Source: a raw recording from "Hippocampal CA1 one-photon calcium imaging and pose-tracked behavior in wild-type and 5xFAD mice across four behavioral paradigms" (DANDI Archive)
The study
The collection (201 sessions, 47 mice) was made for asking how hippocampal CA1 cells represent place, movement, objects and context across days, genotypes and treatments (saline or MK-801).

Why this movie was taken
It is one routine recording of many, not chosen for what it shows. Wild-type male F34, 13 months, freely explores a round 98 cm arena on day 1 of 3; no injection that day. A head-mounted miniscope images dorsal CA1 through a GRIN lens; GCaMP6s brightens as calcium rises in active neurons. Left: fluorescence, fixed contrast. Right: local dF/F above each pixel's 30th percentile, diffuse background removed, black 0 to white +57%; field-wide changes show only on the left. 178 frames, each averaging 10, about 0.34 s apart, 0-59.43 s (from 396 s into the session); 2.53 µm pixels. The authors' video was motion-corrected and lossy. The animal is not shown. Scored behaviour: mostly slow (0-8 cm/s) until about 40 s, then 7-19 cm/s; motionless 18.5-27.4, 29.2-30.5, 36.3-37.7 s; auto-scored rearing 0-4.1, 4.5-5.4, 11.9-24.4, 31.9-37.1, 41.2-42.6 s and at the end; mainly by the wall, middle zone 6.9-8.7, 15.2-18.0, 44.7-46.4, 55.2-59.4 s.

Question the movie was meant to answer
Which CA1 spots change in calcium, when, and does their activity relate to the mouse's movement, rearing or position?

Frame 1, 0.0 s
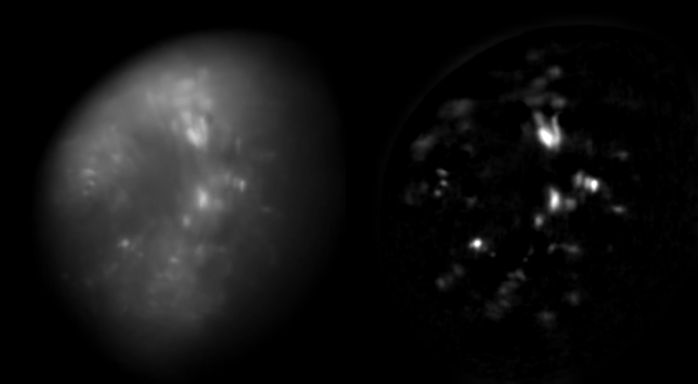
Dorsal CA1 pyramidal cells sit in a thin, densely packed layer, where each combines input from CA3 and entorhinal cortex with control by local interneurons. In other work, many of these cells fire in particular places, often more strongly while the animal runs, and neighbouring cells need not share a preferred place. A burst of spikes opens voltage-gated calcium channels. GCaMP6s reports the calcium rise but decays over about a second or more, so glow outlasts firing. The recording asks which cells become active as this mouse rears, pauses and moves around the arena.

A sparse subset is active now, while the mouse is scored as rearing. The strongest dF/F comes from a forked cluster, an elongated source with a bright pair beside it, and an isolated compact source across a quieter gap; many others are weakly raised and most of the field is near baseline. The larger patches span several tens of micrometres, more than one soma, so they probably combine neighbouring cells, processes and out-of-focus light. The diffuse raw glow probably mixes background with unresolved neuropil and deeper cells. Calcium already high at the start may reflect earlier spikes, so one frame cannot tie these cells to rearing or place.

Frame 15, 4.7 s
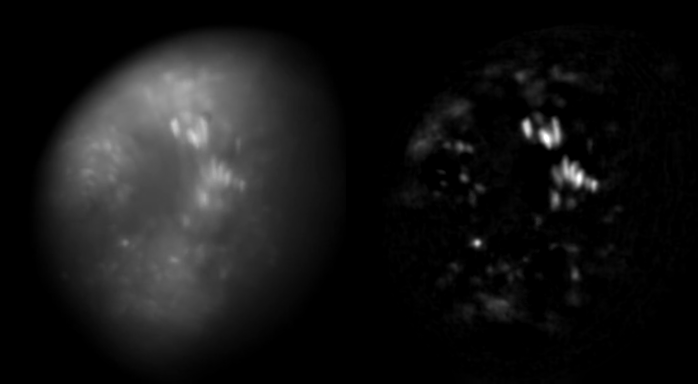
The active set of CA1 cells is turning over: some cells are recruited while others, active at the start, let their calcium fall. An elongated source beside the forked cluster rises from about 1.7 s and is bright by 4 s, while the fork itself stays raised. Next to the earlier bright pair, several narrow parallel sources come up between about 3 and 4.7 s as the outer member of that pair dims. Their separate onsets support the idea that these patches contain several cells or processes, though scattered light still mixes them.

The original elongated source and the isolated compact one fade over several seconds. That is slower than GCaMP6s decay alone would usually give, so they probably kept firing at a lower rate. The first recruitment falls within a scored rear, but the later one straddles its end and a second rear, and other cells fall during the same rear. Rearing alone therefore does not explain the pattern; changing inputs and local inhibition could.

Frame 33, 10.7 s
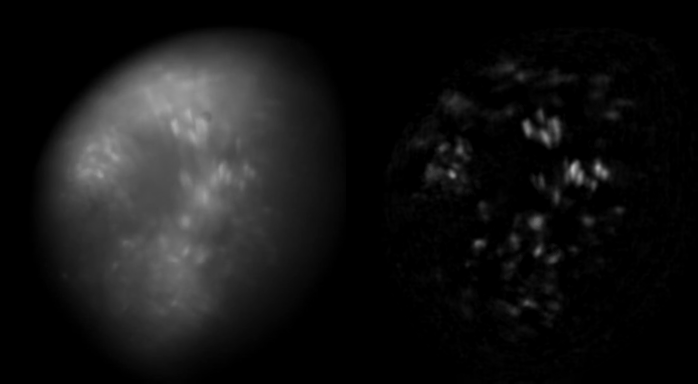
CA1 activity shifts from a few strongly active groups to a wider set of moderately active cells. The forked cluster and its elongated neighbour lose calcium gradually over about 6 s. This is too slow for indicator decay alone, so their firing probably tapers rather than stops. The parallel sources stay bright until about 8.7 s, then weaken unevenly, while a new pair beside their outer end rises between 9.1 and 9.7 s. This staggered handover within one small region again points to separately driven cells. Farther out, another source rises by 6.4 s, just before the mouse enters the middle zone, and then declines.

In the fine cluster across the quiet gap, one cell turns on between 7.4 and 8.4 s, while the mouse is in the middle zone (6.9-8.7 s). The new pair, and a scatter of cells below that has risen by 10.7 s, including a soft, round source that is probably out of focus, instead follow its return to the wall and precede the next scored rear. Different cells thus come up during and after the crossing. A change of place input is possible, but one crossing cannot separate place from heading or elapsed time.

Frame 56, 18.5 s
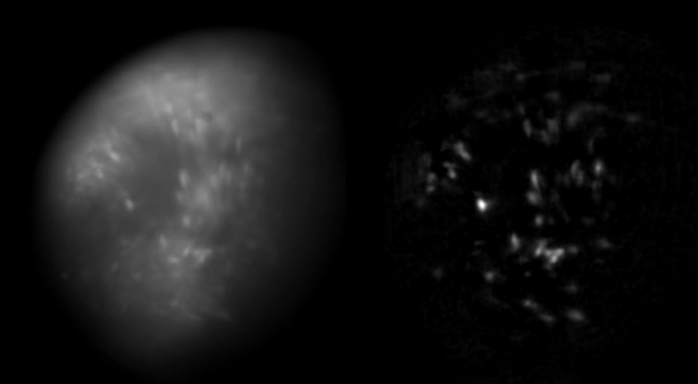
CA1 activity passes to new cells in successive steps, while the earlier groups wind down. Recruitment of the lower group begins at about 10.7 s, when one arm of a V-shaped cluster and a neighbouring source rise; a compact source at the edge of the quiet gap follows by 11.4 s and the other arm by 11.8 s. Most of this precedes the rear scored from 11.9 s, so the rear did not start it. The first V arm fades and brightens again by 16.8 s, which suggests a second burst. Across the gap, a round source rises by 14.1 s, before the mouse enters the middle zone at 15.2 s, and its elongated neighbour rises between 15.1 and 16.5 s, around the entry. The forked cluster and parallel sources keep fading.

The compact source dims, recovers, then jumps to its brightest between 17.1 and 17.8 s. That burst falls inside the middle zone (15.2-18.0 s) and before the mouse is scored motionless at 18.5 s, so it cannot be put down to rest. Place or heading input could contribute, but the mouse averages only 1-2 cm/s here, and activity keeps changing throughout one continuous scored rear, so neither label alone accounts for the sequence.

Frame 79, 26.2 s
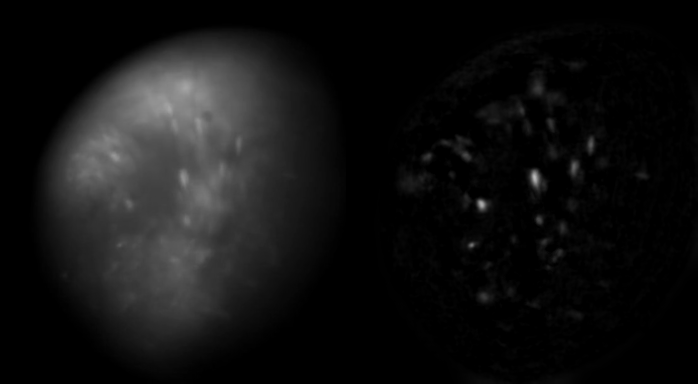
CA1 keeps changing its active set although the mouse is scored motionless throughout, so running cannot drive this turnover. The elongated cell across the gap was losing calcium when stillness began, then ignites again between 19.1 and 20.5 s to about three times its level, while its round neighbour fades. It peaks near 21 s and declines slowly until nearly 25 s. Such a slow decline needs continued spiking, perhaps from sustained input for the mouse's current place or posture. The V-shaped cluster and lower groups lose calcium steadily, leaving fewer strongly active cells.

Other responses are shorter or later. A blurred source, probably out of focus, appears near 21 s and fades within a few seconds, while sources farther from the gap rise separately at about 22 and 26 s. The compact cell declines until 24.8 s, then brightens again by 25.9 s, which suggests another burst. That burst and a small new source nearby follow the scored end of rearing at 24.4 s, but one coincidence cannot separate posture from spontaneous reactivation at rest. In other work, CA1 cells can burst during sharp-wave ripples at rest, but this frame rate cannot resolve them.

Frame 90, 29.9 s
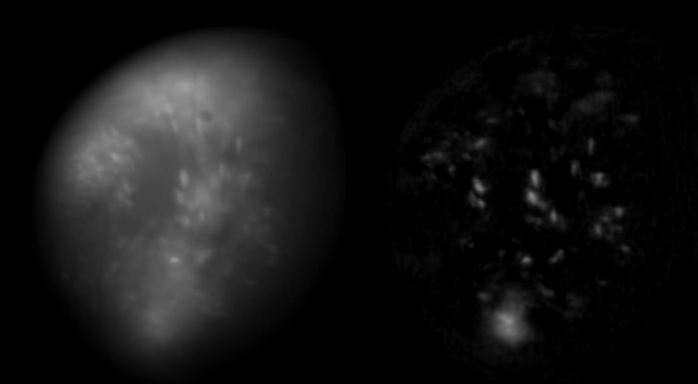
CA1 switches from a few active cells to broad recruitment within about two seconds, in the gap between two motionless bouts. A compact cell in the lower group appears by 27.5 s, peaks near 28.5 s and then declines. A neighbour of the gap-edge compact cell rises by 28.2 s, and a chain of cells beside the long-active bright source follows between 28.5 and 28.9 s. Cells farther from the gap join through 29.9 s, while established sources stay in place as they fade, which argues against tissue shift. The mouse averages no more than 1 cm/s and no rear is scored, so its place hardly changes; a small movement or a shift in arousal could contribute, but one episode cannot separate these.

Near the bottom, a broad patch starts to brighten clearly at about 28.5 s, as the chain appears, and grows sharply by 29.9 s in raw fluorescence too. It spans roughly 100 µm without resolvable cells, so it probably reflects deeper cells or neuropil out of focus, though a non-neuronal source, if labelled, cannot be excluded.

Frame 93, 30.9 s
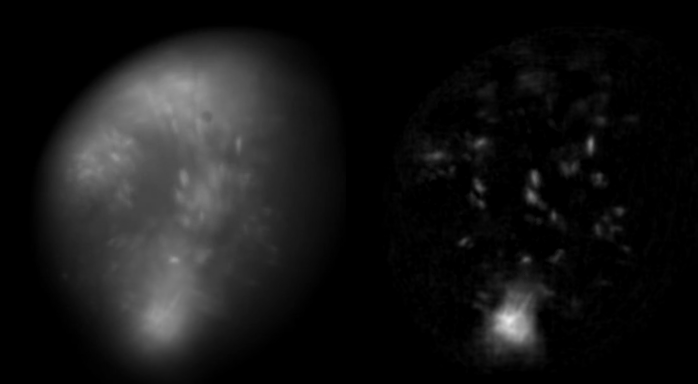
A large local calcium event near the bottom of the CA1 field intensifies and spreads upward, while most of the cells recruited around 28-30 s lose calcium. The patch brightens quickly through 30.6 s, then more slowly, in raw fluorescence as well as dF/F. Fine oblique streaks now emerge from its core, so the source is not wholly featureless, as I described it earlier. They suggest bundled dendrites or axons lit together, with out-of-focus cells adding the haze. Astrocytes are possible if labelled, but the patch exceeds a typical single astrocyte territory. Growth over several seconds suggests sustained or spreading activation rather than one brief burst.

The patch grew while the mouse was scored motionless and before the next rear, so neither locomotion nor rearing readily explains it. Elsewhere, a small source left of the lower group rises by 30.2 s, and a narrow cell far from the gap brightens by 30.6 s, as stillness ends. Individual cells thus continue to switch independently of the patch.

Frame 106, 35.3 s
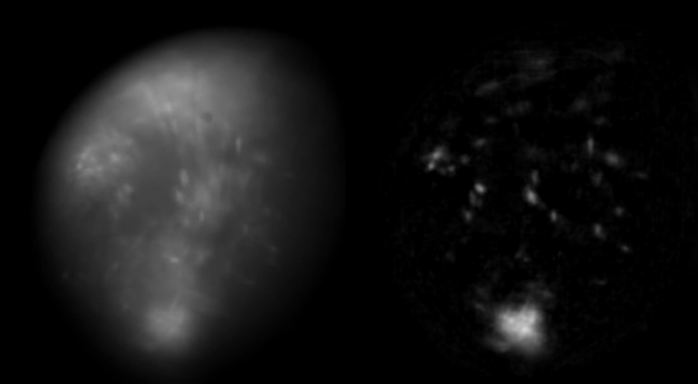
The large calcium event stops growing and begins a slow decline. The patch is brightest around 33 s, then dims through 35.3 s in raw fluorescence as well as dF/F. The upper haze and oblique streaks weaken first while the core stays raised, so the active territory contracts. A rise lasting over four seconds implies prolonged firing or slow calcium release rather than one burst. That keeps astrocytes as a possibility beside a bundle of neuronal processes and out-of-focus cells. The scored rear begins at 31.9 s, near the peak, and the decline falls within it, so rearing did not start this event.

Elsewhere, the fine cluster across the quiet gap brightens by about 32 s and stays active, probably through repeated spiking. The gap-edge compact cell fades to baseline and stays there. Its neighbour, recruited near 28 s, also fades, then brightens again by 35.3 s, after a soft source below it has risen by 34.2 s. Such separate timing within one rear favours cell-specific drive over a shared posture signal.

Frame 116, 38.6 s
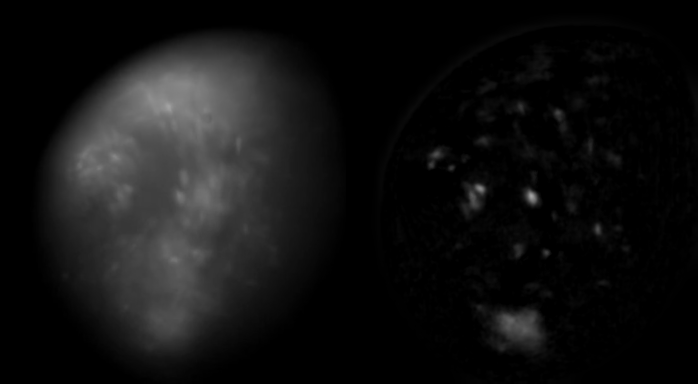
The large CA1 calcium event keeps subsiding while a few cells elsewhere fire anew. The patch dims steadily and in place, its upper haze nearly gone by 38.6 s, and raw fluorescence falls too. The core loses half of its excess signal about every 2 s in a smooth exponential, about as fast as the quickest single-cell decays here. Firing or release has therefore probably largely stopped, leaving calcium clearance and the slow indicator to set the pace. The decay continues smoothly through the scored stop, the end of rearing and the return of movement, so none of these visibly resets it.

At the gap-side end of an oblique row of cells, one cell brightens by 36.9 s and peaks near 37.6-37.9 s, while the next in the row fades. This fits renewed spiking during stillness, though ripples remain unresolved. Across the gap, a group that had been dimming brightens sharply between 37.9 and 38.6 s, just after stillness ends. Movement, place or arousal input could recruit it. A slight edge shift coincides, but neighbouring cells stay in place and do not brighten with it, so calcium is likelier.

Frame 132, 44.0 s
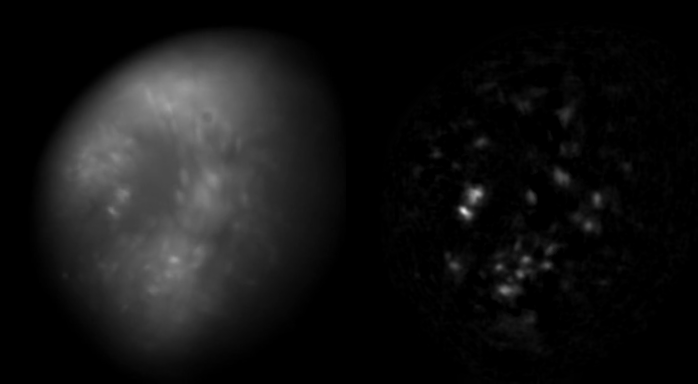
CA1 activity shifts from the large, slow event to many discrete cells as the mouse speeds up. One cell above the fading patch appears by 39.6 s, before the scored faster movement, and strengthens through 41.3 s. A neighbour follows by 42.3 s, and several more light up between 43.0 and 44.0 s, along with separate sources farther from the gap. In other work, running increases firing in many CA1 place cells, so speed or new positions probably contribute. The broad recruitment precedes the scored middle-zone entry at 44.7 s, so that crossing did not start it.

Across the gap, the recently active group fades by 41.3 s, then brightens again by 42.3 s with a second source below it. Both jump by 44.0 s, suggesting renewed bursts. The first rise falls within a scored rear, but the stronger one follows it. The cell at the gap-side end of the oblique row declines throughout, so movement does not excite all cells alike. The patch is almost at baseline, ending an event of roughly 15 s.

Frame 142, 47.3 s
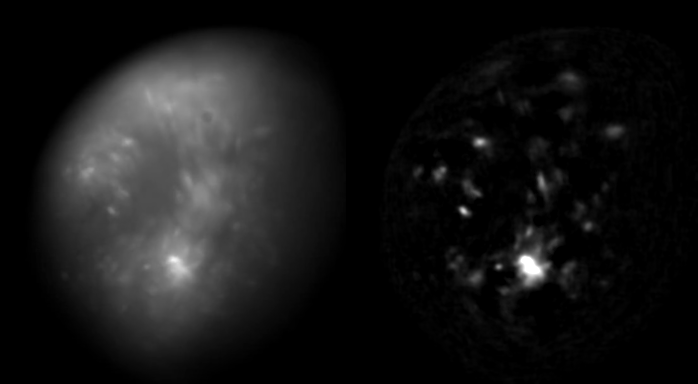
CA1 activity concentrates in the lower group, where one compact source leads and its neighbours follow. The leader occupies the same spot as the compact cell that fired near 28.5 s. It starts to rise at about 43.5 s, before the mouse enters the middle zone at 44.7 s, and is half-way up by about 45 s. The adjacent source reaches half its rise only around 46.3 s, and short oblique sources join from 44.7 s. They merge into an intense core by 47.3 s, bright in raw fluorescence too, so activity appears to spread outward from one cell rather than start everywhere at once. A surrounding haze with short streaks suggests processes and out-of-focus cells active with it, plus scattered light. The event sits above the earlier large patch and has a sharper core, so it looks separate. Because it starts before the crossing and keeps growing after the exit, with no rear scored, middle-zone entry did not start it; running could contribute.

Across the gap, the upper member of the active pair fades while the lower stays bright until about 46.7 s. A source above them peaks near 46 s, and another farther out follows. On the opposite side, a thin process-like source emerges by 46.3 s. Running thus accompanies selective turnover, not uniform excitation.

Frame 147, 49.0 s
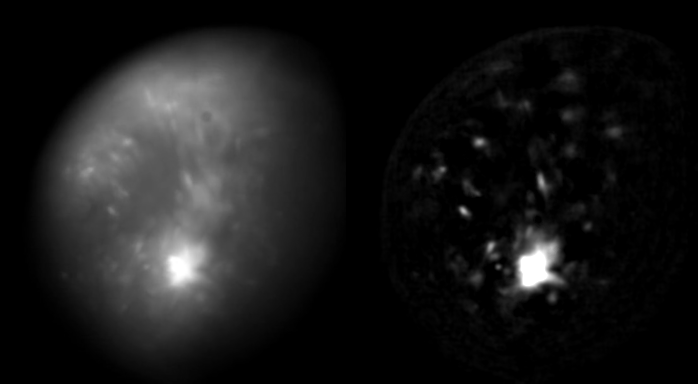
A local calcium event in the lower CA1 group becomes much larger, while most sources outside it quiet slightly. The core widens only a little to 48.0 s, then expands faster through 49.0 s, in raw fluorescence as well as dF/F. Haze spreads above it, and a tapered streak extends from its lower edge after 48.3 s, probably a bundle of processes. The core now reads at maximum over many cell widths, so individual cells and the true peak are hidden. A small source beside it rises from 48.3 s, which suggests neighbours are being recruited.

The growth runs on well beyond the middle-zone visit and with no rear, which argues against a place-driven burst. The faster expansion coincides with the mouse reaching about 19 cm/s, so running could add to it, although the earlier patch grew in near-stillness. In other work, synapsin-driven viral GCaMP can itself cause slow, plateau-like calcium waves in CA1 (PMC11265795); that, synchronous firing or astrocytes, which CAG-driven vectors can also label (PMC8426581), are possible here. Meanwhile sources farther from the gap fade, but the elongated central source and the lower cell of the pair across the gap stay active, so the recruitment remains local.

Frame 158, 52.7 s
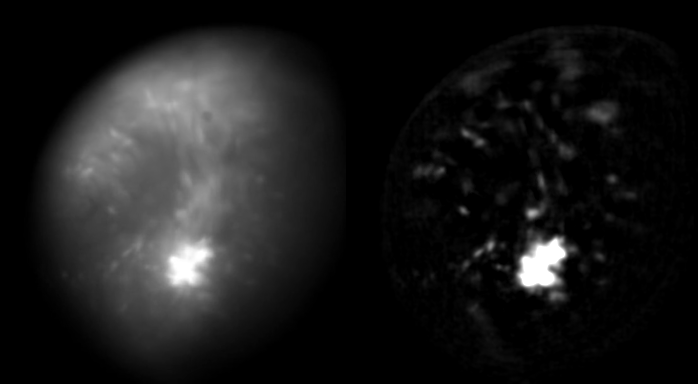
The large lower CA1 event stops spreading quickly and settles into a lobed plateau about 130 µm across. By 49.7 s, calcium in the upper haze rises enough to form a second intense lobe, and the outline then changes little through 52.7 s. Raw fluorescence in that lobe still climbs until about 52.4 s, so its cells keep accumulating calcium after the spread has slowed; in the lower core saturation hides any change. The remaining haze weakens, so part of the surrounding neuropil or out-of-focus tissue is probably recovering. The upper lobe follows the lower core, some 70 µm away, by two to three seconds, which fits neighbouring groups recruited in turn. That pace is roughly like reported expression-related waves (5-25 µm/s, PMC11265795), but those spanned 200-300 µm, so the match is incomplete; astrocytes remain possible.

Just above, a compact source rises from about 51.7 s and strengthens by 52.7 s, with a faint curved process leading toward the elongated central source. An oblique row beside the event also brightens by 52.7 s, as the lower cell of the pair across the gap fades. The mouse keeps running at about 19 cm/s without rearing or entering the middle zone, so neither explains these onsets; running or wall position could contribute.

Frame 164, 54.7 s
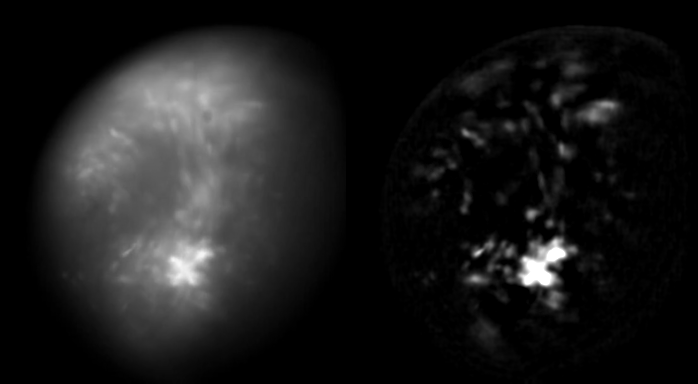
The large lower CA1 event begins to wind down while calcium rises in cells on its gap-facing side. Its outer parts lose calcium first: the notch between the lobes deepens and the saturated territory shrinks from about 53.4 s, while raw fluorescence dims too. Like the earlier patch, it contracts toward a core, consistent with firing tapering unevenly or calcium clearing slowly.

Beside it, the oblique row brightens by 53.4 s, then separate sources fill the space between row and event from 53.7 s. A flatter source below them strengthens through 54.7 s. Raw signal rises here as well, so fading haze alone is unlikely to have unmasked them. Activity may be passing to neighbours, but shared running or location input could recruit them independently. A soft source far above also climbs steadily, which favours some distributed drive. These onsets precede the middle-zone entry at 55.2 s and involve no rear, so neither starts them.

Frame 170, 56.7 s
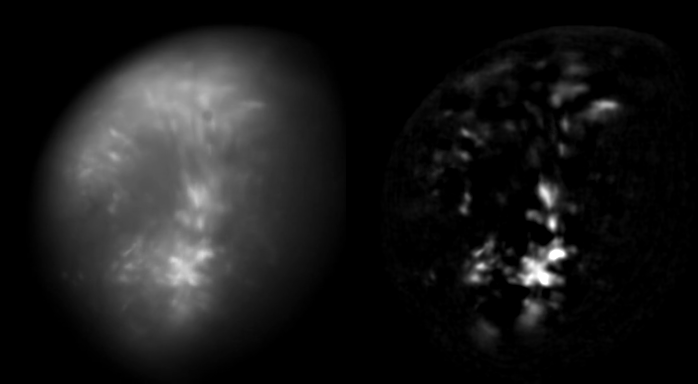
CA1 recruits a new group on the far side of the small sources above the large event as the event loses calcium. A tapered source, barely raised at 55.1 s, climbs steadily from about 55.4 s and is bright in raw fluorescence too by 56.7 s. Its converging streaks and length of several soma widths suggest neighbouring cells with their processes. A compact source between it and the event jumps after 55.7 s, while its neighbour changes little, so scattered light from the event is an unlikely cause. The rise follows entry into the middle zone at 55.2 s, during running without rearing, which fits place or heading input, but one entry cannot establish tuning.

The large event's saturated area breaks into separate cores with radiating arms, supporting several sources with uneven tapering. Below it, a soft, probably out-of-focus patch rises from 55.7 s. In the side group, the upper oblique cell fades as cells below it brighten, so recruitment there stays cell-specific.

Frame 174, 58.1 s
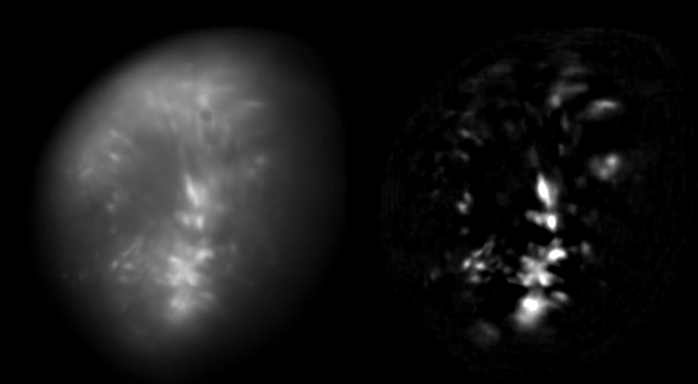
CA1's strong local activity moves into the territory just below the large event, as that event keeps subsiding. The soft patch there climbs steadily from 56.7 s, then gains an intense core by 58.1 s, bright in raw fluorescence too. A flatter source beside it strengthens later, so several cells or processes probably contribute. The patch lies in or near the region of the earlier slow event, so the same tissue may be activating again. Sequential spread from the fading event is possible, but shared input could recruit both.

The elongated central source and the compact cell below it also brighten, suggesting continued spiking. Farther out, a two-lobed soft group is faint at 57.8 s and bright by 58.1 s, an onset fast enough for a synchronous burst. The far-field source that had been climbing dims meanwhile. All this falls within one middle-zone visit without rearing, so place or running may contribute, but zone entry alone cannot set these staggered onsets.

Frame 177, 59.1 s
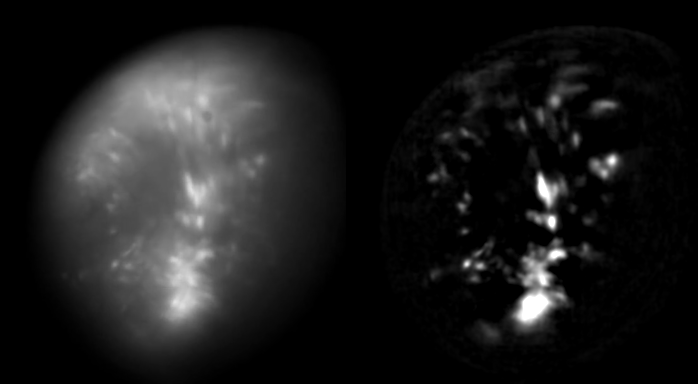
CA1 recruits many scattered cells almost together while the lower patch expands into a large local event. Narrow sources above the elongated central one, a process-like source beside it and cells across the quiet gap brighten mostly between 58.1 and 58.8 s, then largely hold, in raw fluorescence too. Such near-simultaneous onsets across the field suggest a shared input or change in arousal, although many cells stay quiet. The mouse is still in the middle zone but slowing, from about 12 to 7 cm/s on average, so faster running does not explain the recruitment; place, deceleration or preparation for the rear scored from 59.3 s could each contribute.

The lower patch's core widens fastest within the same second and saturates, which suggests more cells or processes joining in. Its growth began earlier, so the shared input probably did not start it; an expression-related wave remains possible. The event above keeps losing calcium in its side arms. The soft group farther out now resolves into three sources, two of them where the pair beside the parallel sources fired near 10 s, which supports several neighbouring cells and suggests the same cells are active again.

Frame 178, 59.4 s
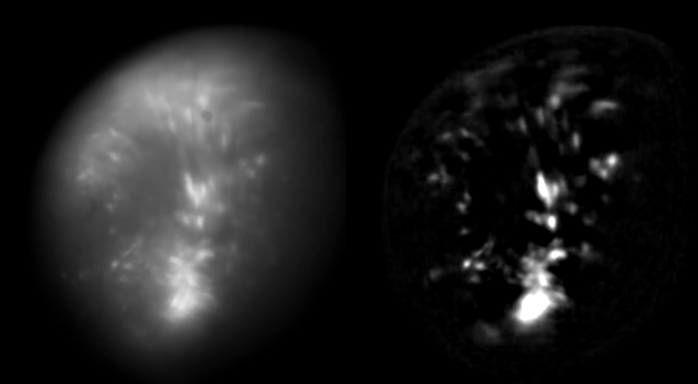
The newly recruited CA1 cells mostly hold their calcium over this last third of a second, as the lower event keeps growing. Its saturated core widens slightly, so firing or calcium release there probably continues, although saturation hides the true rise. One small source between the elongated central cell and the compact cell below it brightens clearly while its neighbours barely change, which suggests separate drive rather than scattered light. The three-source group and the cells across the quiet gap stay raised or dim slightly. With GCaMP6s this slow, persistent glow cannot show whether they are still spiking.

The movie therefore ends with activity still changing. Across the minute, cells changed during running, stillness and rearing, and no scored behaviour matched them all. Some onsets fit movement or place input, but single visits cannot establish tuning. The large slow events arose in both stillness and running, so local network or expression-related causes remain possible.

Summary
CA1 pyramidal cells combine CA3 and entorhinal input under local inhibition. Their spikes admit calcium, which GCaMP6s reports for a second or more after firing. Over this minute, a sparse active set kept changing. The forked and parallel groups that dominated at 0-9 s faded as the lower group and cells beside the quiet gap took over (10-18 s). Turnover continued while the mouse was motionless (18.5-27.4 s), and many cells joined at 28-30 s. A large, slow event near the bottom grew from about 28.5 s, peaked near 33 s, then decayed smoothly, halving about every 2 s, and was nearly gone by 44 s. Discrete cells became active as the mouse sped up (39.6-44 s). One of them, a compact cell in the lower group, led a second large event: it rose from about 43.5 s, its neighbours followed from about 45 s, and a lobed plateau about 130 µm across held at 50-53 s before breaking into separate cores. Tissue just below it rose from 55.7 s and was still growing at 59.4 s, while scattered cells joined at 58.1-58.8 s.

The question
Partly. The movie shows which sources change and when: compare the forked cluster at 0 s, the elongated gap-side source at 26.2 s, the gap-edge pair at 44.0 s and the large lower events at 54.7 and 59.4 s. The link to behaviour is not resolved. Cells rose and fell within single rears and during stillness, so neither rearing nor movement controls activity uniformly. The lower group was recruited from 10.7 s, mostly before the rear scored from 11.9 s. Recruitment around 43-44 s fits faster running, and the rise at 55.4-56.7 s fits middle-zone entry, but other cells faded at these times, and the recruitment at 58.1-58.8 s came as the mouse slowed. Place tuning needs repeated visits with tracked position, and blurred patches mix cells.

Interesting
1. Slow events spanning many cell widths arose in near-stillness (28.5 s) and running (43.5 s). The last grew beside a fading one and partly overlapped the first event's territory. They could be expression-related waves, synchronous firing or astrocyte calcium. Waves reported with synapsin-driven vectors were plateau-like, but broader, 200-300 µm (PMC11265795). A smaller clustered event appears in one minute from an earlier session of this mouse, and none as large in one minute from another active wild-type mouse; this is too little to call it a trait of the animal. I am confident of the events, not the cause. Lower viral doses, astrocyte labelling, two-photon imaging and field recordings would separate these.

2. The second event started from one compact cell, and neighbouring sources in its side group later switched separately (52.4-56.7 s). Activity could pass locally, or shared input could reach cells at different times. Confidence in spread is low. Cell-resolved onset maps over many events, then local silencing, would test it.

3. Cells turned over during stillness: the elongated cell fired again at 19.5-20.5 s and the compact cell by 25.9 s. The compact cell's strongest burst, at 17.1-17.8 s, came before the stop and inside the middle zone. The bursts at rest could reflect reactivation during ripples, or input for current place. The turnover is clear; the ripple link is a guess. Simultaneous field recording and faster imaging would test it.

